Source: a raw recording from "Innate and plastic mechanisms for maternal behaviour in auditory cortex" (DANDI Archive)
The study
Virgin female mice can learn to retrieve isolated pups while co-housed with a mother and litter. The authors imaged calcium in auditory cortex neurons during tones, pup distress calls and calls morphed in tempo (changed interval between syllables), asking how much call sensitivity is innate and how experience and oxytocin shape it.

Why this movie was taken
It is one of many recordings made to measure neuronal responses to calls of different tempo; it was not chosen for its content. During earlier co-housing, slowed calls were played to this virgin while her oxytocin neurons were inhibited with halorhodopsin; imaging was 24 h after her first retrieval. In vivo two-photon imaging of synapsin-driven GCaMP6f in neurons: a cell brightens as calcium rises with firing. One grey panel, 3.9 frames per second, 0 to 58.62 s of clip time, cut from a longer recording (raw frames 218-451 of 826). Morphed calls were played, but sound times are not stored. Scale is not recorded; the view may be rotated or mirrored. A running mean of 5 frames (1.3 s) and spatial smoothing blur fast events; flickering grain is photon noise. Contrast is fixed; motion and bleaching are uncorrected.

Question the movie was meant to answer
Do neurons in this field change brightness while tempo-morphed calls are played, and if so which ones, when and for how long?

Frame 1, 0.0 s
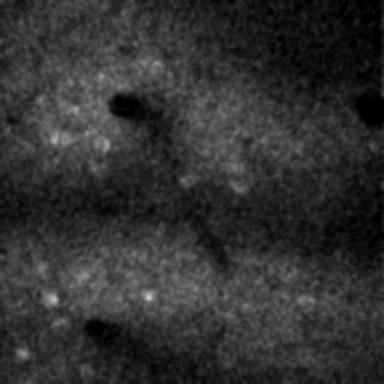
Auditory cortex in this mouse turns sound into patterns of firing across excitatory and inhibitory neurons, and the synapsin promoter drives GCaMP6f in both. When a neuron fires, calcium enters through voltage-gated channels, binds the sensor and brightens the cell, then is pumped out over hundreds of milliseconds or more. Pup calls are trains of syllables, so a tempo-selective neuron must combine excitation and inhibition across successive syllables. The experiment asks whether these neurons respond to calls of altered interval, in a virgin that heard slowed calls while her oxytocin neurons were silenced.

At this moment the network looks mostly quiet. Diffuse fluorescence comes from neuropil, the mesh of dendrites and axons, and only a handful of cell bodies stand above it. Several, including the pair beside the large vessel, look like partial rings, as expected when GCaMP stays out of the nucleus. A few compact spots are brighter; they could be firing neurons, or cells with high resting calcium or heavy expression, and one frame cannot separate these. Blood vessels lack sensor and appear as dark holes and streaks, while the broad dim bands are probably shadows of vessels above, so weak signal there need not mean silent neurons.

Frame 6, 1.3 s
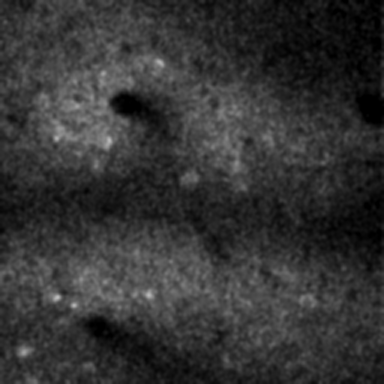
The tissue most likely moved slightly through the imaging plane here, so these changes are weak evidence of firing. The vessels carry no sensor, yet the thin oblique one fades and shortens while several neurons change outline: the cell near its upper end becomes rounder, its neighbour dims, and the ring beside the lower vessel fades. Calcium cannot reshape a vessel, but a small shift in depth would cut both vessels and cell bodies at new levels. Breathing or body movement could cause it.

The best candidates for real activity are a small spot that appears near the lower vessel in the last half second and a brighter edge on a cell above the large vessel. Either could equally be a structure entering focus. The few brightest cells mostly persist, which leans toward high resting fluorescence, though GCaMP6f decay and averaging make 1.3 s a short test. No coordinated, call-like response is evident.

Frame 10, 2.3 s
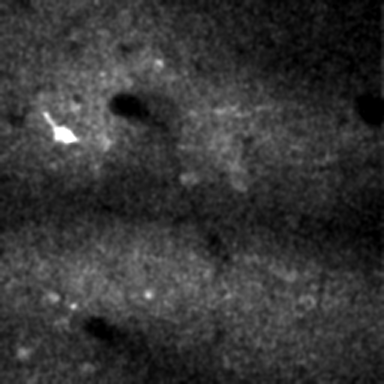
One neuron beside the large vessel has started firing strongly, almost certainly in a burst. Its soma was barely distinct from the neuropil at 1.3 s, then brightens in every frame and is at the top of the display range by 2.0 s, so the real peak is hidden. A process lights up with it, probably a dendrite in which back-propagating spikes open voltage-gated calcium channels. Because the running mean stretches any onset over about 1.3 s, the true rise may have been abrupt.

Unlike the earlier changes, this one is hard to blame on movement: the adjacent cells and the vessel's core hardly change. The two spots noted at 1.3 s, on the cell above the large vessel and beside the lower vessel, also brighten until about 1.5 and 2.0 s and then hold. They could be weaker transients in a soma edge and a neurite, although they began with the small tissue shift. Strong firing is still sparse, as expected: in awake rat auditory cortex, sounds typically drive fewer than 5% of neurons strongly at any instant (PMC2214813). It could be call-evoked or spontaneous; with no sound times, the movie cannot say.

Faint thin fibres also appear across the large vessel from this cell. They may be active neurites, or fibres drifting into focus.

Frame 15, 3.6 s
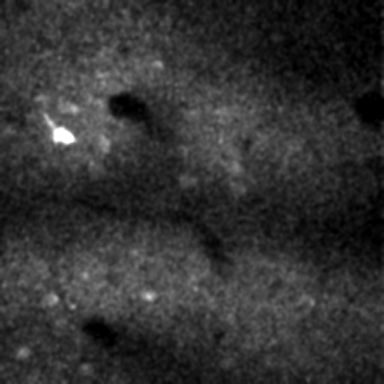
The firing neuron still holds very high calcium, 1.6 s after its soma first reached the top of the display range. Continued spiking could sustain this, but one large burst could also do it: a high peak takes time to fall back below the ceiling, and the running mean adds about 1.3 s. Its process stays bright until about 3.1 s, then thins and dims by 3.6 s, while the soma's pointed edge shrinks slightly. Calcium may be clearing first from the thin process, where membrane pumps serve little volume.

Tissue movement is an equally good explanation for the dimming. Over the same last half second the thin oblique vessel reappears and lengthens, while the ring-shaped neuron in the lower tissue loses its outline. The fine fibres across the large vessel fade with them, so they were more likely neurites drifting through focus than active ones. The compact spot on the cell above the large vessel, bright since about 1.5 s, begins to fade by 3.6 s, and the one beside the lower vessel has been fading since about 2.6 s; brief weak transients would do this, but so would the same focus change. No other soma reaches a comparable level, so strong firing remains confined to one cell.

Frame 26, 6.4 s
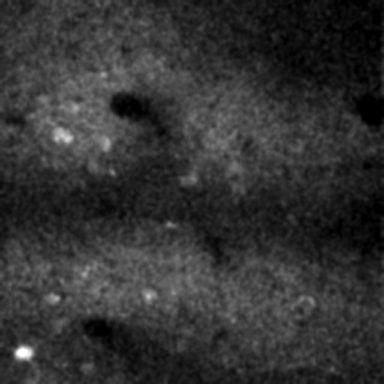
The first neuron is now clearing its calcium while a second one starts to fire. In the first cell the process fades into the neuropil by about 5.1 s, and the soma then drops steadily from the display ceiling to a patchy, moderate glow by 6.4 s. Its neighbours stay fairly steady, so this is mostly real decay, and the process-first order supports faster clearance from a thin neurite. About 3 s near the ceiling is long for GCaMP6f after one brief burst, even with averaging, so spiking was probably prolonged or repeated.

The second neuron, in the tissue beyond the lower vessel, was a dim soma until 4.6 s, brightens from 5.1 s and saturates by about 5.9 s. It was already in view, and its rise begins before the ring-shaped neuron regains its outline, so movement is an unlikely cause. The two onsets, about 3 s apart, could reflect different sounds or independent spontaneous firing. The returning ring most likely reflects focus, since its centre stays dark and its rim only modestly bright.

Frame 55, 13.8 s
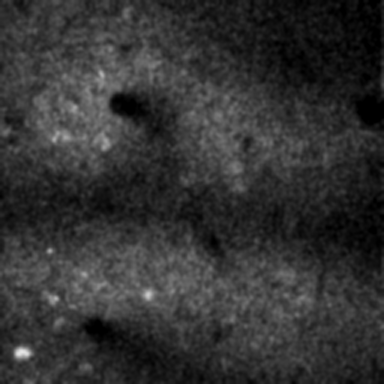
The first neuron fires a second strong burst while the second keeps its calcium high. The first, beside the large vessel, is still patchy at 7.2 s, is back at the display ceiling from about 7.7 to 9.0 s, then falls sharply by 9.5 s and fades to faint flecks by 13.8 s. Pumps alone could only lower calcium, so renewed spiking is likely, and the adjacent cell and the vessel's core hardly change. Its process barely brightens this time, so the burst was probably shorter, or the process lay slightly out of plane.

The second neuron peaks near 6.7 s, then declines in steps, losing more than half of its rise by 12.8 s before brightening again at 13.8 s. GCaMP6f would have fallen well within that time after one burst, so it is probably firing repeatedly. That duration makes a response to a single syllable unlikely. Both cells are high together near 8 s, which a shared input or chance could explain.

The compact spot on the cell above the large vessel, bright in the first seconds, returns for about 2 s around 10.0 s. Recurrence in one place favours a calcium transient, since a similar small tissue shift at 11.5 to 12.3 s does not bring it back. Two tiny points far apart flare together near 6.9 s, and another near 13.6 s; they may be boutons or neurites. By 13.8 s the cell across that vessel fades while a thin vessel emerges elsewhere, which suggests movement rather than silencing.

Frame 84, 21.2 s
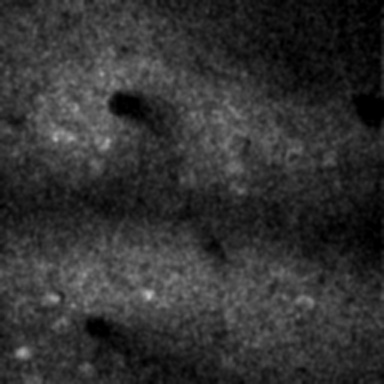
The second neuron fires once more, then stops and clears its calcium. Its soma climbs from its partial decline back to the display ceiling at about 15.1 to 16.1 s, drops clearly by 17.4 s and is near its opening level by 19 to 20 s. The high calcium since 5.9 s was therefore at least two overlapping episodes rather than one plateau, and a fall within about three seconds shows that its pumps work once spiking ends. The slight recovery by 21.2 s could be sparse spiking or a focus change. Movement alone is unlikely to explain the fall, because the soma was saturated when the ring-shaped neuron was last in focus, yet stays moderate now that the ring has returned.

Two cells near the lower vessel look rounder and fuller from 17.4 to 20.0 s, then shrink slightly. The thin oblique vessel sharpens over the same period, so a focus shift explains this as well as firing does. The first neuron stays near rest, so no new strong response is evident.

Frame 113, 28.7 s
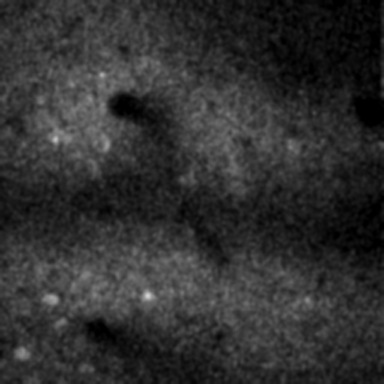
The second neuron, beyond the lower vessel, fires again, in a shorter episode than before. Its soma dims further by 22.5 s, jumps close to the display ceiling by 23.8 s, stays bright through 26.1 s, then falls to a moderate glow by 27.4 to 28.7 s. The fast rise and slower fall fit calcium entry during a burst followed by extrusion. Focus alone is unlikely, because the ring-shaped neuron is visible both when this soma is dim (22.5 s) and when it is bright (26.1 s). Repeated episodes could follow sounds or intrinsic bursting.

Three tiny bright points, much smaller than somata, flare in the lower tissue: one near 22.8 s and two beside the lower vessel near 23.6 to 23.8 s. Each rises and falls progressively over about 2 s, whereas a one-frame detector event spread by averaging would switch on and off abruptly. They are more likely boutons or short neurites with a brief calcium rise, although a passage through focus is possible. The ring-shaped neuron loses its outline as the oblique vessel lengthens, probably through tissue movement. No wider response is evident.

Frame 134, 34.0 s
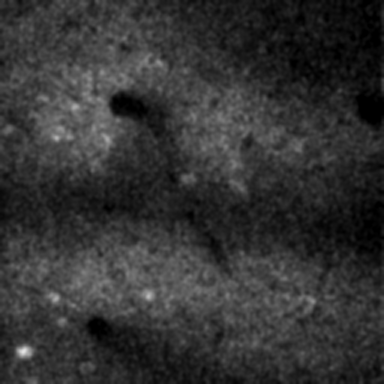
The second neuron, beyond the lower vessel, is probably firing again in smaller, closely spaced bouts. Its soma brightens from a moderate glow to a plateau at about 30.5 to 31.7 s, eases through 32.3 to 33.3 s, then climbs again by 34.0 s. Both bouts stay well below the display ceiling, at roughly a third of the rise seen near 6.7 s, so fewer spikes were probably involved. The first rise is ambiguous, because the ring-shaped neuron returns to focus at the same time. The second is stronger evidence of calcium entry: the ring is already visible at 33.3 s, and the two compact cells near the lower vessel dim as this soma brightens. Its repeated activity need not follow calls, and without sound times the two cannot be linked.

Between those two compact cells, a partial ring brightens along one edge at 29.7 to 30.5 s and fades by 31.2 s. It could be a neuron with a brief, weak transient, the nucleus excluding sensor, or a soma briefly crossing focus. The first neuron shows no new strong episode, so activity remains sparse rather than shared across the field.

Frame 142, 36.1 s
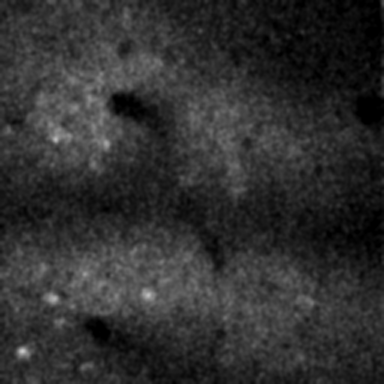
A compact spot on the cell above the large vessel probably has a short calcium transient. It brightens from 34.1 s, is clearest at 34.6 to 35.1 s and is nearly gone by 36.1 s, which fits a few spikes followed by calcium extrusion. The same place lit up in the first seconds and again near 10 s, at similar strength. Recurrence favours activity in one soma edge or dendrite, although each appearance came with a slight tissue shift in the same direction, so focus may contribute.

Tissue movement probably accounts for the other changes. The sensor-free vessels change shape: the thin oblique vessel shortens and the large vessel loses its trailing limb. The neuron between them fades into the neuropil from about 34.8 s and the ring-shaped neuron loses definition, so their dimming need not mean reduced firing.

The second neuron, beyond the lower vessel, peaks near 34.3 s and has lost about a fifth of its brightness by 35.3 s. The two compact cells near that vessel do not fade with it, so its bout is probably easing. No coordinated response appears.

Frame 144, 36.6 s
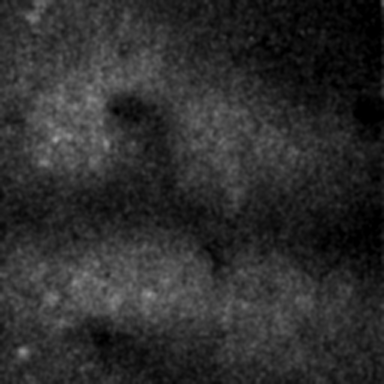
The brain has probably moved abruptly relative to the imaging plane, so this interval says little about firing. Three separated neurons, the second neuron and the two compact cells near the lower vessel, fade together within half a second, and the ring-shaped neuron blurs into the neuropil. Synchronous silencing would not alter vessels, yet the large and lower vessels become paler and less sharply bounded. They carry no sensor, so fluorescent tissue is being averaged into their place. The vessels also slide together in one direction, by roughly a quarter of a soma's width by 36.6 s, so the tissue has shifted sideways and probably in depth; the running mean still mixes views from before and after, so the true jump is larger. A body movement is a likely cause, but whether a sound provoked it is unknown.

A patchy structure at the field's edge, above the large vessel, and a spot below the first neuron's neighbourhood emerge by 36.6 s. Both probably entered focus, though calcium transients cannot be excluded.

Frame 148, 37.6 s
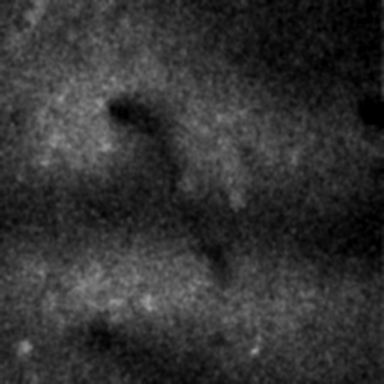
The tissue pauses at a displaced position after its jump and only begins to return at the end, so most changes here again come from focus rather than firing. The vessels lie farthest from their earlier places, by about half a soma's width, from roughly 36.9 to 37.4 s. As the running mean stops mixing in views from before the jump, the large vessel regains a sharp dark core and its trailing limb, the thin oblique vessel lengthens, and the one at the far edge darkens, while the lower vessel stays blurred. The earlier view has not returned: no soma is back near the display ceiling and the ring-shaped neuron stays blurred. Activity in those cells therefore cannot be judged.

A cell at the lower corner, beside the lower vessel, dims through 37.1 s and recovers by 37.6 s, most simply by drifting out of focus and back. A small spot with a short thread attached appears far along the lower tissue from 37.1 s. It could be a neurite with rising calcium, but a neurite or soma edge entering focus is at least as likely.

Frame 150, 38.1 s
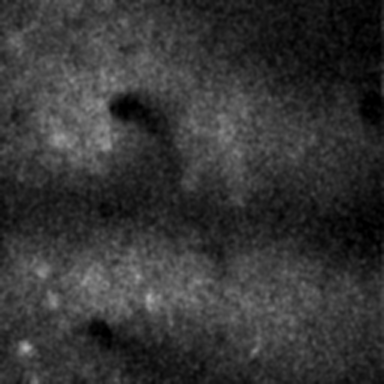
The tissue is still moving, now sliding back toward its place before the jump, so these changes are poor evidence of firing. The vessels' sideways displacement shrinks to about a third of what it was half a second ago. Depth has not simply recovered, because the sensor-free vessels change in opposite senses: the lower vessel becomes darker and sharper while the thin oblique vessel pales and shortens, as expected when tissue is cut at a new depth. Two small somata emerge together in the lower tissue, above the lower vessel near the field's edge, and a rounded cell outline becomes clearer beside them. Several cells returning with a vessel's border most simply means refocusing, although small calcium rises could be hidden within it.

The patchy structure that appeared at the far edge after the jump is gone by 38.1 s, which supports the earlier reading that it had only entered focus. The small spot on a thread dims steadily while its thread stays faintly visible; calcium clearance would do this, but so would drift. No neuron shows a strong, isolated response.

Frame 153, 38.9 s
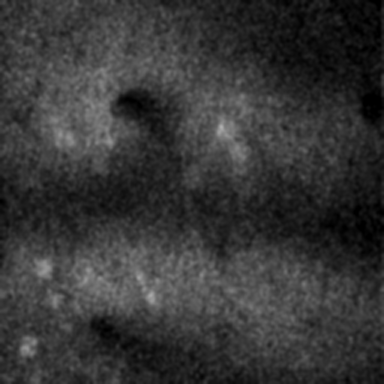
The tissue is still shifting through the imaging plane, so the main candidate for new activity, across the large vessel, stays ambiguous. There a compact spot and an elongated streak beside it emerge together by 38.4 s, and the spot sharpens through 38.9 s. They could be a soma and dendrite sharing a calcium rise. But the large vessel's trailing limb pales and the lower vessel loses its sharp core over the same frames, so a neuron entering focus explains them at least as well. The vessels have slid back to, and slightly past, their places before the jump, yet the thin oblique vessel has almost vanished. The tissue is therefore being cut at a different depth.

The cell at the lower corner supports movement: it is compact and bright at 38.4 s, then a dim-centred ring by 38.9 s. A section now passing through its sensor-poor nucleus would do this, whereas clearance alone should dim the whole soma. In the lower tissue, a spot resolves into a thin process with a bright end, probably a neurite aligning with the plane, and the small soma near the field's edge grows clearer.

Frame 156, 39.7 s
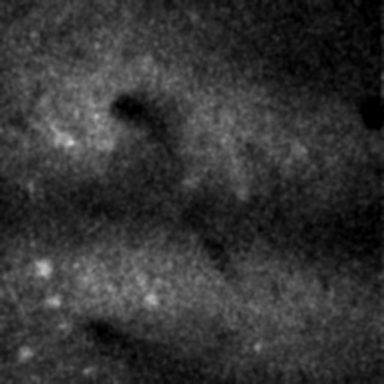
The tissue is moving through the imaging plane again, and the candidate for activity across the large vessel now looks more like a neuron crossing focus than one that fired. Its compact spot holds until 39.2 s, weakens by 39.4 s and has merged into the neuropil by 39.7 s, while the streak thins and its brighter part lies farther along. Calcium extrusion could dim both, but half a second is short for GCaMP6f decay under this averaging. Over the same frames the sensor-free large vessel regains its dark core and trailing limb, and the thin oblique vessel lengthens.

The small soma in the lower tissue near the field's edge brightens steadily to become one of the brightest cells by 39.7 s. It was faint before the jump, so it may simply lie at the depth now being imaged, although a calcium rise cannot be excluded. The cell at the lower corner loses its ring and becomes compact again, as when a section leaves the nucleus. The thin process in the lower tissue disappears, leaving only its bright end.

On the other side of the large vessel, a cell brightens along one edge by 39.7 s, with a short thread attached. That may be a starting calcium rise in soma and neurite, but refocusing could equally explain it.

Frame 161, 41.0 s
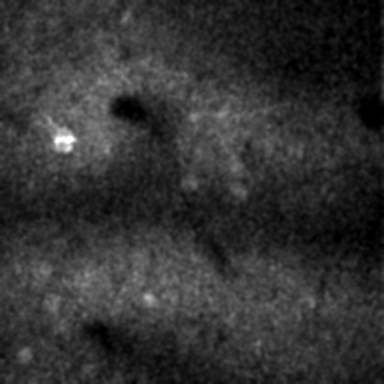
A neuron beside the large vessel, probably the first neuron firing again after a long quiet spell, is undergoing a strong calcium rise. The edge that was only modestly bright at 39.7 s nears the display ceiling by 40.2 s, and the glow then spreads around the soma until a bright ring encloses a small dim centre, probably its sensor-poor nucleus. This favours the calcium rise over refocusing left open at 39.7 s: the adjacent cell shows no comparable gain. A burst would fit, with its onset stretched by the running mean.

Focus still shifts underneath, as the large vessel loses its trailing limb while two somata near the lower vessel fade and two across the large vessel become rounder. The ring's emergence and the process's thinning after 40.4 s may therefore be partly movement. Fine fibres reappear across the large vessel, as in the first neuron's opening episode; they could be active neurites, or this depth may simply bring them into view.

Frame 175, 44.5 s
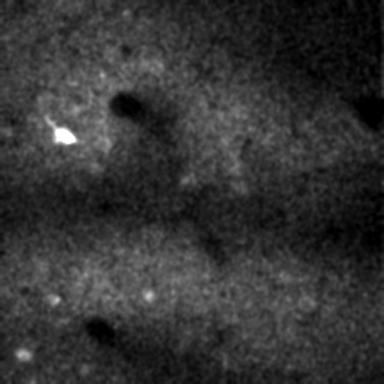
The first neuron, beside the large vessel, is firing again in a prolonged episode. Its whole soma reaches the display ceiling by 42.2 s, its process brightens with it, and the soma is still there at 44.5 s. More than two seconds at the ceiling suggests repeated spikes rather than one brief burst. The same pointed soma and process as in the opening episode support its identity as the first neuron. The tissue, still displaced slightly until about 43.5 s, slides back to its place before the jump by 44.5 s without the soma losing its brightness, so focus is not what lit the cell. The process is brightest near 42.5 s and then holds somewhat lower, while the saturated part of the soma shrinks slightly from about 43.5 s, so firing may be easing. The dim centre seen at 41.0 s vanishes, through saturation or a shift off the nucleus.

The fine fibres across the large vessel fade by 42.2 s, just as this soma peaks, so they were probably drifting through focus rather than sharing its activity.

Two small cells flanking the lower vessel brighten modestly, but the ring-shaped neuron regains its outline and the thin oblique vessel pales over the same interval. Refocusing explains these at least as well as firing, and no field-wide response is evident.

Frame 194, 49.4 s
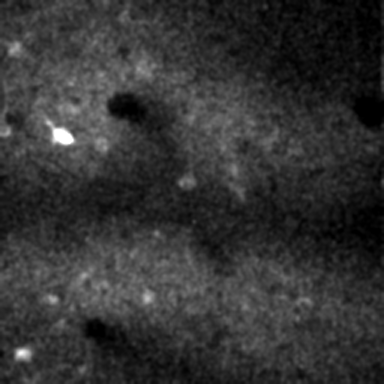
The first neuron, beside the large vessel, does not finish its episode but fires again before it has cleared. Its soma turns patchy and its process thins by 46.1 s, then both recover by 47.1 s and the soma stays at the display ceiling through 49.4 s. Pumps alone could not reverse a decline, so renewed spiking is likely, though focus may contribute to the dip.

Meanwhile the lower-corner cell, the second neuron, brightens in two steps, reaching the ceiling by 46.1 s and a higher peak near 48.1 s, then loses roughly 40% of its rise by 49.4 s. The two compact cells nearby do not gain with it, which favours calcium entry. The two active neurons are high together here, as they were briefly near 8 s; shared sound input or chance could explain that.

The cell above the large vessel shows the clearest transient so far outside those two. Its soma goes from barely visible at 46.3 s to bright by 47.1 to 47.4 s and fades to about half by 49 s. The tissue's position is steady through the rise, so a few spikes explain it better than focus. From about 47.5 s, though, small somata and a vessel emerge at the near edge as other cells change outline, so refocusing may shape its decay.

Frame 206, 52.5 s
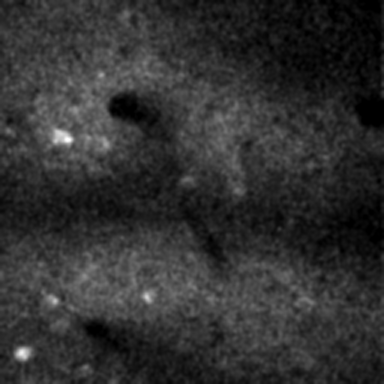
The first neuron, beside the large vessel, has probably ended its prolonged firing and is now clearing calcium. Its process sinks into the neuropil by about 50.9 s, while the soma stays at the display ceiling through 51.5 s, then falls to a patchy, moderate glow by 52.5 s. The opening episode ended in the same order, which fits faster clearance from a thin neurite than from a soma. This episode held near the ceiling for about 9 s, with one dip, against roughly 3 s before, so spiking was probably far more sustained. Focus also shifts, as the thin oblique vessel lengthens and two cells near the field's edge fade, but the adjacent cell holds steady, so movement alone is unlikely.

The second neuron, at the lower corner, dims until about 51.5 s, then brightens as the first declines. Renewed spiking would explain this, though refocusing could contribute. These opposite trends argue against one shared drive sustaining both cells.

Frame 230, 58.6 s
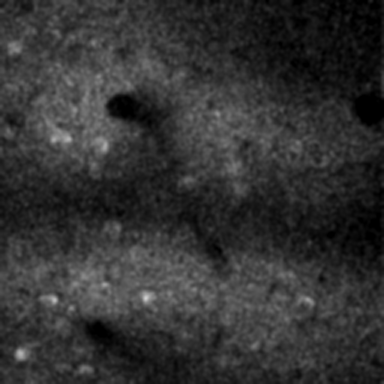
The first neuron, beside the large vessel, fires a new, shorter burst after clearing most of its calcium. Its soma fades through 54.5 s, is back near the display ceiling by 55.5 s with its process faintly visible by 56.6 s, then falls to a patchy, moderate glow by 58.6 s. The tissue lurches slightly at 55.0 to 55.8 s, just as the soma rises, but the soma stays bright as the tissue settles again by 57 s, so movement alone is unlikely.

The second neuron, at the lower corner, completes the brief burst begun at 51.7 s: it peaks near 52.7 to 53.0 s and has lost most of that rise by 54.0 s, before the lurch. It dims further during the lurch and recovers partly after it, which focus explains well. The neighbour's ring sharpens as the ring-shaped neuron and a soma near the far edge appear, which favours refocusing. A tiny point beside the lower vessel rises from 55.5 s, peaks at 56.6 s and fades over about two seconds, in the place that was bright near 2 s. Its return and slow fall suggest a bouton or neurite with a calcium transient, though both times followed tissue shifts.

Activity thus ends as it began: sparse, in episodes lasting one to several seconds. Two neurons gave the clearest changes, but without sound times neither can be called call-responsive.

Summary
Auditory cortex represents sound through sparse firing: in awake rats, sounds typically drive fewer than 5% of neurons strongly at any instant (PMC2214813). Spikes admit calcium, GCaMP6f brightens, and extrusion then dims the cell. Here two neurons gave the clearest changes.

The first, beside the large vessel, rose steeply by 2.0 s, stayed near the display ceiling for about 3 s and cleared. It fired a second strong burst at 7.7 to 9.0 s, was quiet until about 40 s, then stayed near the ceiling from 42.2 to 51.5 s with one dip, and fired again around 55.5 s. The second, at the lower corner, peaked near 6.7 s, lost more than half of its rise by 12.8 s, rose again to a peak near 15.4 s and cleared by 19 s. It was active again near 24 s, weakly near 31 and 34 s, and strongly near 46 to 48 s and 52.7 s. Calcium falls between episodes suggest intact extrusion.

A cell above the large vessel is a third, less certain candidate: a spot on it brightened at 1.3 to 3.3 s, near 10 s and near 35 s, and its soma near 47.4 s. Several tiny points also flared for about 2 s, probably boutons or neurites.

Tissue movement altered many other cells. An abrupt jump near 36.6 s displaced vessels and neurons together by up to about half a soma's width. The tissue did not return until about 44 s, and it shifted slightly again near 50 to 52 s and 55 s.

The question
The movie answers it partly. Two neurons changed brightness in ways movement alone is unlikely to explain, in episodes of about 1 to 12 s. The first neuron's onset (1.3 to 2.3 s) is clearest, because adjacent cells and the vessel core stayed steady, followed by its second burst (7.2 to 9.5 s). The second's onset (5.1 to 5.9 s), fall (16.4 to 18.7 s) and return (22.5 to 26.1 s) are next. The third cell's soma transient near 47.4 s came while the tissue was steady. Other candidates could not be separated from refocusing, especially from 36.1 to 41 s. Whether calls drove any episode, or which tempo did, cannot be judged without sound times, and brief responses may have been missed.

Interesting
1. The first neuron stayed near the ceiling for about 10 s with one dip, and the second kept high calcium for about 11 s through two overlapping episodes. Both far exceed GCaMP6f decay after one burst. In trained mice, auditory cortex bursts to a brief learned sound lasted only 100 to 200 ms (PMC7459331), so one short sound is an unlikely cause. Repeated firing is fairly likely; persistent activity, recurrent input or an interneuron's high rate could produce it. Cells in two other recordings from this mouse also stayed bright for about 7 to 17 s. Cell-attached recording with cell-type labels, in silence and during calls, would test this.

2. The first neuron's process dimmed before its soma as two episodes ended (about 3.6 to 6.4 s and 49.4 to 52.5 s). Faster clearance from a thin neurite is plausible, but saturation hides the soma's early decline and small tissue shifts accompanied both, so confidence is low to moderate. Faster volumetric imaging below saturation, with a calcium-insensitive structural marker, would test it.

3. The first neuron resumed strong firing about 3 s after the jump, following some 30 s of little activity. In two other recordings from this mouse, some neurons also brightened within about 0 to 3 s of a jump (near 18 and 29 s). Movement or arousal may excite some cells, or a sound may have caused both. In other mice, locomotion reduced sound-evoked responses on average, while ongoing activity often rose with running speed (PMC10499203), and brief twitches excited some auditory cortex neurons and suppressed others (PMC13326863). Confidence is low, because these are few events and focus shifts with each. Motion-corrected imaging with pupil, running and sound records, over many movements, would test it.

